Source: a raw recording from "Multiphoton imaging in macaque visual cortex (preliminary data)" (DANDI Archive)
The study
Visual cortex (V1/V2) of pig-tailed macaques was labelled with a calcium indicator by a viral vector and imaged in the living animal with two- or three-photon microscopy at several depths, while gratings of varied direction and spatial frequency were shown. The collection was made to measure visual responses.

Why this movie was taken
It is one recording of several, not chosen for what it shows, and may be uneventful. Male macaque 132, 4 years old; one plane 350 µm deep, two-photon at 920 nm. The marker is GCaMP6s (AAV(PHP.eB)-CAG-GCaMP6s), brighter when calcium rises in active cells and their processes. One grey panel; fine flickering grain is imaging noise. The clip runs 0 to 59 s (201 frames, about 0.3 s apart; clock estimated from the stimulus rhythm). A grating is shown for 2 s about every 3.8 s throughout (12 directions, 5 spatial frequencies), but onsets and identities cannot be aligned to the frames. Two raw frames are averaged per frame, then a running mean of 3 and 1 px smoothing, so fast changes are blurred. No motion or bleaching correction; fixed contrast, gamma 0.8. The scan was resampled to a square; scale not recorded; the picture may be rotated or mirrored.

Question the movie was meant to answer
Does fluorescence change in labelled cells or processes while gratings are shown, and if so where and when?

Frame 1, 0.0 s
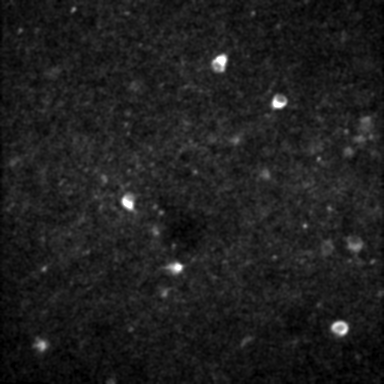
This is a patch of living macaque visual cortex 350 µm down, probably layer 2/3, where neurons receive visual drive relayed from layer 4 and from their neighbours, and many fire best to particular orientations, directions and spatial frequencies. Spikes open voltage-gated calcium channels; calcium binds GCaMP6s, which brightens within a few hundred milliseconds and fades over a second or more, so brief bursts become slow transients. Changing the grating every few seconds asks which cells respond; a well-tuned cell should answer only some presentations.

Expression is sparse: about half a dozen bright cell bodies stand among dimmer ones. Several show a bright rim or crescent around a darker centre, as expected when the indicator fills cytoplasm but stays out of the nucleus; the more filled ones may be cut off-centre or have indicator in the nucleus. One soma tapers into a short process, and the scattered puncta are probably dendrites or axons crossing the plane. The dark, unlabelled patch beside that cell may be a blood vessel or its shadow. CAG is not neuron-specific, so some cells could be glia. One frame cannot separate high calcium from high expression, so this is the baseline against which activity must be judged.

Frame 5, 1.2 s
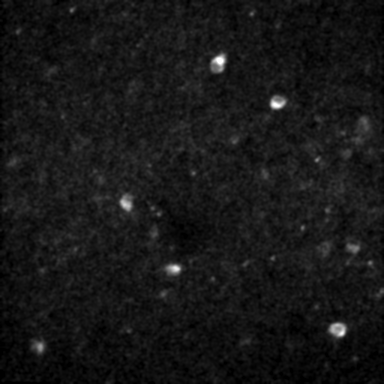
The labelled cells and neuropil lose signal together over this second, most simply because calcium is clearing after activity that began before the clip; no cell brightens in response to a grating. The soma beside the dark patch falls steadily and loses about a third of its signal, while the uppermost soma and its neighbour lose about a tenth to a sixth, an underestimate because they begin near the display ceiling. Unequal losses over about a second suit GCaMP6s releasing calcium from cells that had fired to different extents.

The cortex also moves, probably with pulse or breathing: every cell shifts the same way and then starts back, the tapering soma looks blunter, and the ringed cell's nuclear hollow is less distinct. Slightly different slices of cytoplasm and nucleus are therefore being sampled. The displacement reverses while the dimming simply continues, however, so movement is a poor explanation for the whole loss. Early bleaching is unlikely too, because the laser had already been scanning this recording for about seven minutes. Shared dimming is still weak evidence for a visual response; a rise confined to some cells would be stronger.

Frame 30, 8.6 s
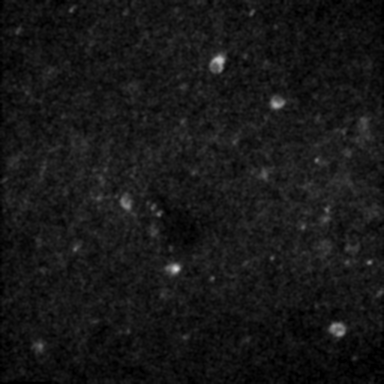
Two puncta, one close to the soma beside the dark patch and one farther out in the neuropil, light up sharply at 6.2 s together with several other fine processes, the first good candidate for stimulus-driven calcium. Both at least triple between 4.7 and 6.2 s and lose more than half of that rise by 8.6 s, a time course that suits GCaMP6s in axonal boutons or short dendritic segments. The bright somata stay flat and most of the other puncta hardly change, and the neuropil lifts only slightly, so the event is selective. The tissue sways back and forth every 2.4 s or so, probably with breathing, and passes through nearly the same lateral position around 4 and 8.9 s without lighting these puncta. A focal shift is therefore less likely than calcium, though not excluded for every process.

The bright somata lose roughly half of their signal by about 4.7 s, then level off; the uppermost begins to recover at 8.6 s. Such a lasting, shared fall fits calcium clearing from an active start, with slow depth drift as the main alternative. No soma shows a complete transient.

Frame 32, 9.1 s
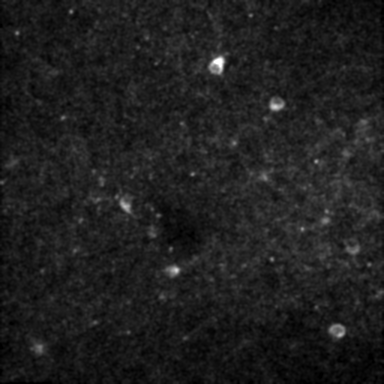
A population response begins here, in somata as well as neuropil. The uppermost soma leads: its cytoplasm gains about 60% from 8.6 to 9.1 s around a nucleus that stays darker. Its nearest bright neighbour rises by about a quarter and the soma beside the dark patch by over a third, while the soma below the patch dims slightly. A rise over half a second suits spike-driven calcium entry reported by GCaMP6s, and the unequal gains suggest cells driven to different extents, perhaps by the current grating. The faint ringed cell across the dark patch nearly triples, and the diffuse neuropil brightens most around it, as expected if many local axons and dendrites became active with it.

The tissue moves too: all cells shift together, the tapering soma shows its process again, and some puncta vanish as others appear. The plane is probably cutting slightly different depths, which could exaggerate the gain of single cells. It could hardly brighten the haze over one whole side of the field far more than the other.

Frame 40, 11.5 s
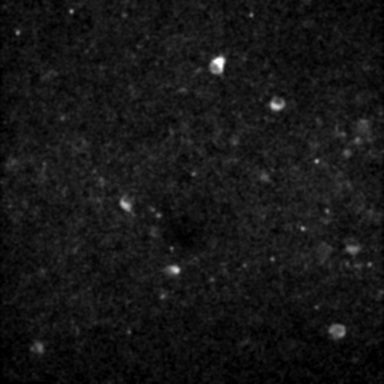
The neuropil around the faint ringed cell goes through a slow rise and fall, the strongest sign so far of a population response. Its glow peaks at 10.0 s, fades from 10.3 s and is largely gone by 11.5 s, halving in about 0.8 s, which suits many axons and dendrites falling quiet as GCaMP6s releases calcium. The ringed cell shares the response: having been near its floor at 8.6 s, it rises more than fourfold to a peak near 10.3 s and then declines, so its change from ring to bright bar is probably calcium filling out its cytoplasm as much as focus. The glow is far stronger across the dark patch than on the opposite side, so a change in overall light is unlikely. This peak also comes 3.8 s after the flash of puncta at 6.2 s, one grating interval, a first hint of visual drive.

The uppermost soma peaks with the neuropil but fades more slowly, keeping about four fifths of its signal at 11.5 s, perhaps because somatic calcium clears later than calcium in thin processes. The tissue sways throughout, and the lowest ringed cell loses its hollow, so depth probably adds to the late drop.

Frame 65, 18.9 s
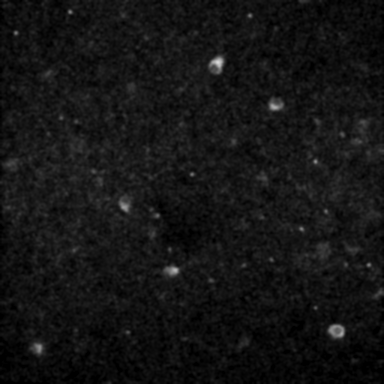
The neuropil goes through another bout of activity here, peaking at 17.4 s and quiet again by 18.9 s. It brightens on both sides of the dark patch, and several faint somata brighten with it between 16.5 and 18 s, including a faint ring and a small cell near the soma beside the patch. This suits many axons, dendrites and a few cells firing together while GCaMP6s lags and then clears. The peak falls 7.4 s after the one at 10.0 s, close to two grating intervals. A smaller lift comes at about 15 s.

The two puncta that flashed at 6.2 s flash again at about 13.9 s, also two grating intervals later, although the neuropil barely moves. That suits boutons or dendritic spots answering some gratings and not others.

A pair of puncta at the edge of the dark patch also brightens, from 15.3 to 16.5 s, then returns to its earlier level by 18.9 s. It is weaker evidence, because an unrelated punctum and the lowest ringed cell brighten over the same seconds as the tissue drifts, so depth may carry them all. The uppermost soma dims by 13.9 s and then roughly holds, as expected if calcium is clearing after its 9–10 s transient.

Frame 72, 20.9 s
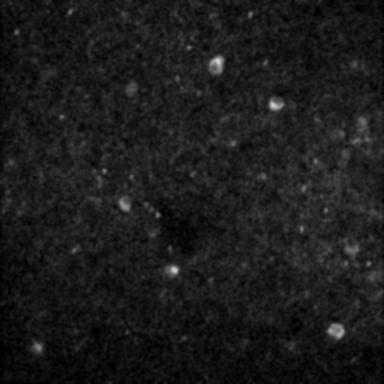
The neuropil around the faint ringed cell brightens again, in the same region as the rise near 10 s, fitting renewed activity in the same group of axons and dendrites. It is low through 19.5 s, begins rising by 20.1 s and is still climbing at 20.9 s. The ringed cell, now seen as a cup of cytoplasm, more than triples within it, and another faint soma emerges to the side of the uppermost cell. The uppermost soma and its neighbour gain about a fifth and a third, so the drive reaches beyond the glowing region. Since GCaMP6s lags spiking, such a build-up could follow a grating.

The tissue also shifts between 19.5 and 20.1 s, then moves partly back, as it does every 2.4 s or so. With that shift the row of puncta near the dark patch returns, and the lowest ringed cell later loses its clear hollow, so the plane is probably changing depth slightly. The row is therefore poor evidence of local calcium. The regular sway has often passed without any such glow, which makes it a poor explanation for the neuropil.

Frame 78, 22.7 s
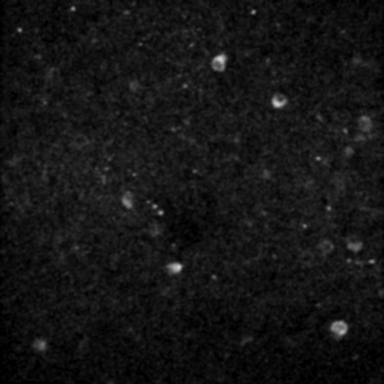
The neuropil around the cup-shaped cell across the dark patch completes its rise and fall: its glow peaks at about 21.2 s, weakens by 21.8 s and is largely gone by 22.4 s. The cup-shaped cell peaks at 21.5 s and has lost nearly half of its rise by 22.7 s. This repeats the fade near 11 s and fits axons, dendrites and a cell falling quiet while GCaMP6s releases calcium. The haze on the far side of the dark patch changes much less, so the loss is regional.

A rhythm is now emerging: puncta or neuropil have peaked at about 6.2, 10.0, 13.9, 17.4 and 21.2 s, close to the 3.8 s interval between gratings. Different structures take part each time, as expected if each direction and spatial frequency drives its own set of neurons. The tissue sways on a shorter cycle, about 2.4 s, so movement does not set this rhythm.

Movement still affects the picture. From about 22.1 s all cells shift together, a small ringed soma emerges beside the cup-shaped one, and the upper neighbour's nuclear hollow opens. The row of puncta near the dark patch also sharpens with this shift, while the adjacent soma dims slightly, so focus explains the row better than local calcium.

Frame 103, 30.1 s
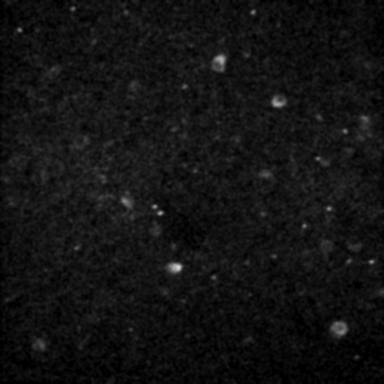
Fine processes keep answering on the grating interval here. A punctum just beside the soma near the dark patch rises about sixfold from 22.7 to 25.1 s, stays bright to about 26.5 s and has mostly faded by 27.7 s. It is one of the two that flashed together at 6.2 and 13.9 s, and 25.1 s is again one grating interval after the neuropil peak at 21.2 s. At 28.6 s the neuropil across the dark patch rises weakly in the same region as at 10 and 21 s, while the outlying punctum brightens too. Calcium in boutons or dendritic segments fits this timing better than focus, because the tissue's 2.4 s sway does not match it.

The row of puncta at the edge of the dark patch behaves differently. Two of its members weaken at 25.1 s and are bright again at 30.1 s, and the soma below the patch follows them, so a slightly different depth may carry both.

No bright soma shows a convincing transient. The cup-shaped cell stays faint after its decline, and a faint soma between it and the upper neighbour becomes a clearer bar by 30.1 s, which remains ambiguous. The weak 28.6 s rise shows that the strong regional bouts are not a fixed response to every grating.

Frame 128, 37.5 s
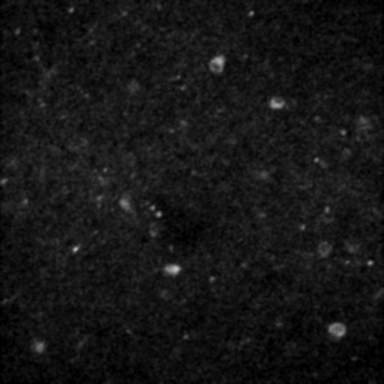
A single fine process gives the clearest repeated calcium signal so far. The punctum away from the bright somata, on the far side of the soma near the dark patch, climbs from faint at 30.1 s to a peak near 33.3 s, dips at about 34.2 s, peaks higher at 36.3 s and is still bright at 37.5 s. With its earlier flashes near 6.2, 13.9, 25 and 28.8 s, these peaks fall close to the grating rhythm. It is probably an axonal bouton or a short dendritic segment that responds to many of the gratings, with GCaMP6s blurring each burst. The punctum just beside the soma and the outer member of the row at the edge of the dark patch also peak near 36 s, and the neuropil lifts slightly at 32.7 and 36 s.

The soma below the dark patch shows no matching rise, so general brightening cannot explain this. The tissue keeps swaying every 2.4 s, but the punctum does not follow that cycle. Slow depth drift may still influence how bright it looks from one peak to the next; elsewhere a small ringed soma sharpens and the bar-like soma fades by 37.5 s.

The bright somata show no clear transient, and the strong regional neuropil rise does not recur.

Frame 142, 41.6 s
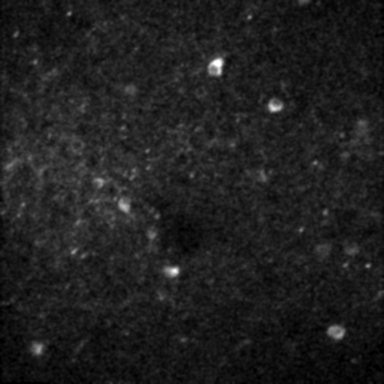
A new part of the population becomes active: the neuropil around the soma beside the dark patch brightens strongly, on the opposite side of the patch from the rises at 10 and 21 s. It is quiet through 39.5 s, starts to lift at about 40.7 s and climbs steeply through 41.6 s, fitting GCaMP6s summing calcium in many axons and dendrites. A small cup-shaped soma next to the soma beside the patch more than triples within it; the cup-shaped cell across the patch rises far less. The adjacent soma gains about two thirds. The uppermost soma's cytoplasm nearly doubles around its darker nucleus and its neighbour gains over a third, while the lowest ringed cell hardly changes, so firing has probably risen in selected cells beyond the glow as well.

Similar sideways displacement near 38.9 s brought no glow, so movement alone is a poor explanation. Depth may still contribute, since the upper neighbour's nuclear hollow opens. The isolated punctum peaks once more at about 40 s, near the expected grating time, and then weakens. The neuropil rise itself starts off that rhythm, so ongoing cortical activity may contribute to it alongside any grating.

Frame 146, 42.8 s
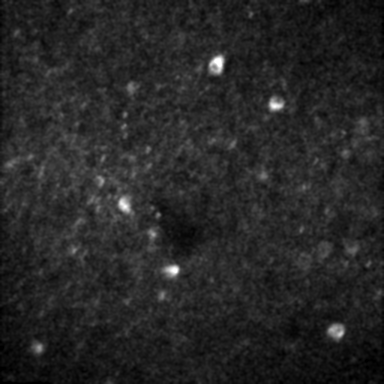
The bout is now carried by most labelled cell bodies as well as neuropil. The soma beside the dark patch gains over three quarters between 41.6 and 42.8 s, and the uppermost soma peaks at about 42.5 s around its darker nucleus. Its neighbour, the soma below the patch and the lowest ringed cell each gain about a third, as expected if GCaMP6s is summing calcium from recent spikes in many neurons. The neuropil around the soma beside the patch is strongest near 42.2 s and then softens, while the haze across the patch keeps rising, so activity is spreading, or a second group of inputs is joining. The small cup-shaped soma next to the soma beside the patch fades after 42.2 s.

Three evenly spaced puncta above that small soma strengthen from 41.3 s, are brightest at 42.2–42.5 s and weaken by 42.8 s. They are probably boutons along one axon that is active with this neuropil: they rise severalfold from near background as the local glow builds, and earlier swings of the tissue did not reveal them. All the cells shift together and other puncta blur by 42.8 s, so focus may add to their late fading.

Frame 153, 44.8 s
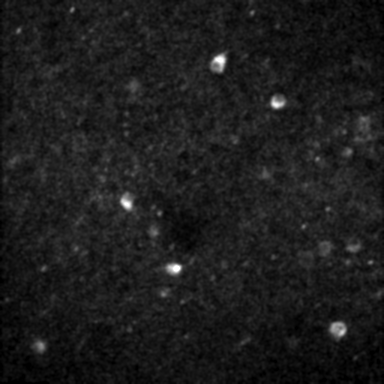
The long bout ends here, after a second part that peaks across the dark patch. The neuropil around the soma beside the patch has been falling since about 42.2 s, while the haze across the patch climbs to a peak at 43.7 s; both then drop together and are much quieter by 44.8 s. The loss across the patch takes about a second to halve, fitting axons and dendrites firing less while GCaMP6s releases calcium. The whole episode lasts roughly 4 s. Its second peak comes 22.5 s after the one at 21.2 s, six grating intervals, so a grating may have driven that part even though the first part started early.

The bright somata follow. The soma beside the patch peaks at about 43.9 s and the soma below it and the lowest ringed cell at about 44.2 s, before dimming modestly, perhaps because somatic calcium clears later. The uppermost soma is already declining, having lost about a fifth of its 42.5 s peak. The soma beside the patch also shows a crescent with a tapering process, sharpest at 43.4–43.7 s, then blunter as the cells shift. Because the tissue sways continuously, its movement at the end of a bout is no special sign of a focal cause.

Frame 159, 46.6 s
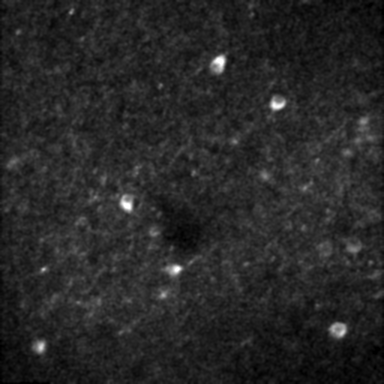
The population rises again only about a second after the long bout ended, in somata and fine processes together. The neuropil keeps dimming to a low at about 45.4–45.7 s, lifts at 46.0 s and is still climbing at 46.6 s, strongly between the soma beside the dark patch and the soma at the tissue's far lower edge and also across the patch. The bright somata trace the same dip and rise: the uppermost, its neighbour and the soma beside the patch fall until 45.7 s, then gain a quarter to a half by 46.6 s, as expected if the neurons fire with the surrounding axons and dendrites. The lower-edge soma, which responded little before, gains about 70%.

This glow resolves into thin oblique strands and small loops, as expected if calcium-loaded processes fill with bright GCaMP6s. The soma below the patch gains a visible process and an isolated punctum sharpens, so a slightly different depth could also reveal fibres. The haze and somata rising with the strands favour real calcium entry. The dark patch brightens somewhat too, probably with glow scattered from its surroundings.

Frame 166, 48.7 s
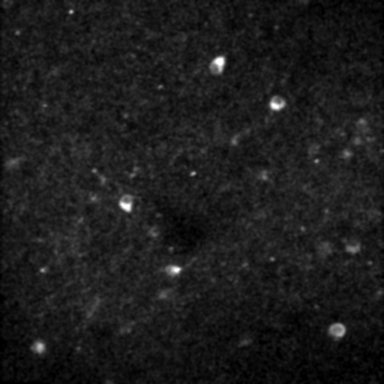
This bout is the strongest so far, and it recruits nearly every labelled cell. The neuropil climbs to a peak at about 47.5 s on both sides of the dark patch, then loses about two thirds of its rise by 48.7 s as firing stops and GCaMP6s releases calcium. The soma beside the patch reaches its brightest, and the uppermost soma, its neighbour, the lowest ringed cell and the lower-edge soma all peak between 47.2 and 47.8 s before dimming by roughly a sixth to a third. The soma below the patch is brightest with its process then too. Cell bodies and fine processes peaking together suits a shared volley of input.

The peak comes 3.8 s after the one at 43.7 s, one grating interval, which supports visual drive; the stimulus that was showing remains unknown. A broad response could mean a grating that suits many of these neurons, or an evoked volley added to an already active cortex.

Depth may contribute to the fade: from 48.1 s an isolated punctum above the dark patch sharpens as the oblique strands dissolve, and the lowest ringed cell's hollow fills in.

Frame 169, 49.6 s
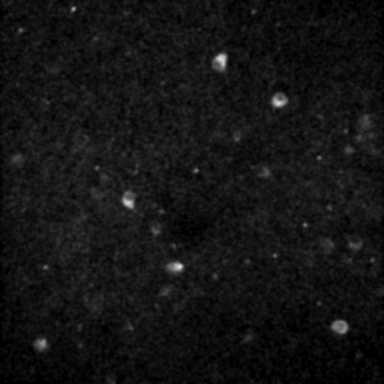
The whole labelled population keeps dimming over this second, most simply because calcium is still clearing after the strong shared bout. The neuropil sinks further on both sides of the dark patch and is close to its resting level by 49.6 s. The uppermost soma and its neighbour each lose about a quarter of their signal and the soma beside the patch about a third, steadily through the interval. All had brightened together in the bout, so their falling together is what GCaMP6s releasing calcium from many recently active neurons would give.

The cells also shift the same way as they dim. The oblique process below the upper neighbour shrinks to a small faint ring, the soma below the dark patch loses its process, and the cup-shaped cell across the patch goes from a bar back to a cup. The plane has therefore probably moved to a slightly different depth, which could add to the fall. The smooth decline, continuing at much the same pace while the tissue sways, gives focus a smaller share.

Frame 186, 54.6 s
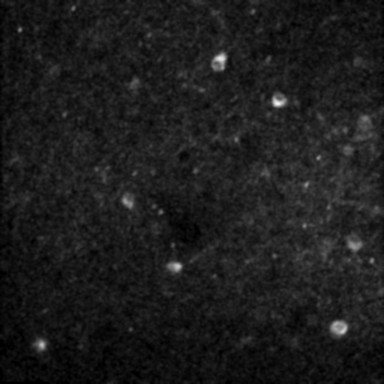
Axons and dendrites begin a new bout here, after about four quiet seconds. The neuropil stays low from 49.6 to 53.7 s apart from a slight lift near 52.5 s; that is long enough to include about 2 s of grating, so at least some stimulation leaves this population quiet. By 54.6 s it brightens, most strongly across the dark patch, in the same region as the bouts at 10 and 21 s. A patch of cortex glowing repeatedly this way suits a local group of inputs with shared tuning; preferred spatial frequency is mapped in fine-scale clusters in macaque V1 [PMC7738493]. Thin strands stand out there, and small round voids elsewhere could be unlabelled somata or capillaries outlined by the glow.

The cup-shaped soma within this region is the best single-cell candidate: it more than triples from about 51.9 to 54.6 s, as it did in the earlier bouts there. The uppermost soma, its neighbour and the lowest ringed cell first fall to a low around 51–52 s and then rise by a third to two thirds, while the soma beside the dark patch ends well below its 49.6 s level, so the response is selective.

Depth still contributes, since the uppermost soma's nuclear hollow opens, the row of puncta returns and a new punctum appears. A grating response is plausible, though which grating is unknown.

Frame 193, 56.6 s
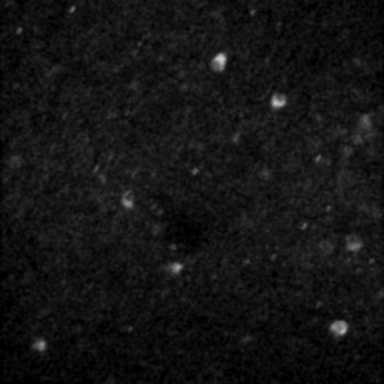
The bout across the dark patch peaks and collapses here, probably as its axons and dendrites stop firing and GCaMP6s releases calcium. Their glow peaks at 55.2 s, is still strong at 55.5 s, drops sharply by 56.0 s and is largely gone by 56.6 s, so the bout lasts about 2–2.5 s. It halves in about 0.8 s, no faster than the earlier bouts, so no sudden focal shift is needed to explain the drop. The peak comes 7.7 s after the one at 47.5 s, two grating intervals, again in step with the stimulus rhythm.

The uppermost soma and its neighbour peak at 55.5 s and lose under a tenth by 56.0 s, dimming mainly afterwards, which argues against lost light as the main cause. The cup-shaped soma within the glow also peaks at 55.5 s, then falls by about a fifth by 56.0 s and almost half by 56.6 s, lagging the neuropil, perhaps because somatic calcium clears later than calcium in thin processes.

The cells shift slightly as this happens. One bright punctum disappears, the strands dissolve, and by 56.6 s the uppermost soma's hollow has filled while the soma beside the dark patch shows a clearer one, so depth may sharpen the fade a little. The identity of the grating is unknown.

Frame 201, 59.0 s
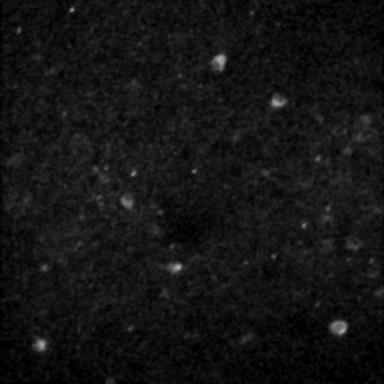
The cup-shaped soma across the dark patch finishes the slow decline that began after the last bout: its cytoplasm dims through 57.5–58.1 s and is only a faint ring by 59.0 s. A loss over about two seconds suits GCaMP6s releasing calcium after spiking and supports its earlier rise as a real somatic transient. The uppermost soma and its neighbour dim as well, as expected because they rose in the same bout.

The neuropil on the opposite side, around the soma beside the dark patch, lifts weakly from about 57.5 s, perhaps through renewed local activity, but never reaches the earlier bouts. A small spot, probably a process or the cap of a soma, emerges there by 57.8 s and strengthens, while a sharp punctum above that soma appears by 58.1 s. As the soma's hollow also fills, depth may explain these changes.

The clip thus ends with recurrent, regional fluorescence changes that are probably neural. Most of their peaks keep time with the 3.8 s interval between gratings, which points to visual drive, but none can be assigned to a particular grating.

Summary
Neurons and fine processes in this patch of macaque visual cortex show calcium through GCaMP6s, which lags spiking and fades over a second or more. The neuropil, probably many axons and dendrites, rose and fell in strong bouts peaking at about 10.0, 17.4, 21.2, 42.2–43.7, 47.5 and 55.2 s, with weaker peaks near 6.2, 28.6 and 32.7 s. The 10, 21 and 55 s bouts share one region, around the faint ringed or cup-shaped cell across the dark patch. The 42 s bout began on the opposite side, around the soma beside the patch, and the 47.5 s bout was the strongest and broadest. Somata responded with the neuropil: the uppermost cell from 8.6 and 41 s, the cup-shaped cell at 10, 21 and 55 s, and nearly all bright somata at 42–48 s.

Most bright somata were strong at 0.0 s, dim by 4.7 s, bright at 42–48 s and dim at 59.0 s. That recovery rules out bleaching as the main cause. The tissue swayed throughout on a 2.4 s cycle, probably breathing, which altered puncta and nuclear hollows but does not follow the bouts.

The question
Yes: fluorescence changes in somata, neuropil and fine processes while gratings are shown, and much of it keeps the grating rhythm. Most neuropil peaks lie close to multiples of 3.8 s apart. Several puncta near the soma beside the dark patch flash on the same rhythm, for example near 6.2, 13.9, 25.1, 36 and 40 s. Neither follows the 2.4 s sway. Companion recordings support this: fluorescence shows a rhythm near the grating interval at 400 µm in this animal, and in the other animal with 4.0 s gratings and, more weakly, with 3.3 s gratings. A deeper three-photon recording showed none.

This is evidence of visual drive, not proof for any one event. Onsets and identities are unknown, the clock was itself estimated from the stimulus rhythm, and some rises (15 s, the start of the 42 s bout) fall off it. Near 51 s an expected peak is missing, as selective tuning would allow.

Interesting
1. One region answered at 10, 21 and 55 s and another at 42 s, probably local groups of inputs with different tuning; preferred spatial frequency is clustered in macaque V1 [PMC7738493]. Moderately confident. Test by aligning many repeats to stimulus onset, with blank trials and a calcium-insensitive red label.

2. Nearly all bright somata were active together at 42–48 s, with two peaks about one grating interval apart. An active cortical state or well-suited gratings could explain this. Confident in the shared rise, unsure of the cause. Test with EEG or local field recordings beside volumetric imaging.

3. Single puncta flash on the grating rhythm while the nearest soma stays quiet, and three evenly spaced ones lit with the 42 s bout. They are probably boutons of axons from cells outside the plane. Moderately confident they are active. Test with fast small z-stacks and reconstruction, asking whether they brighten at fixed focus.

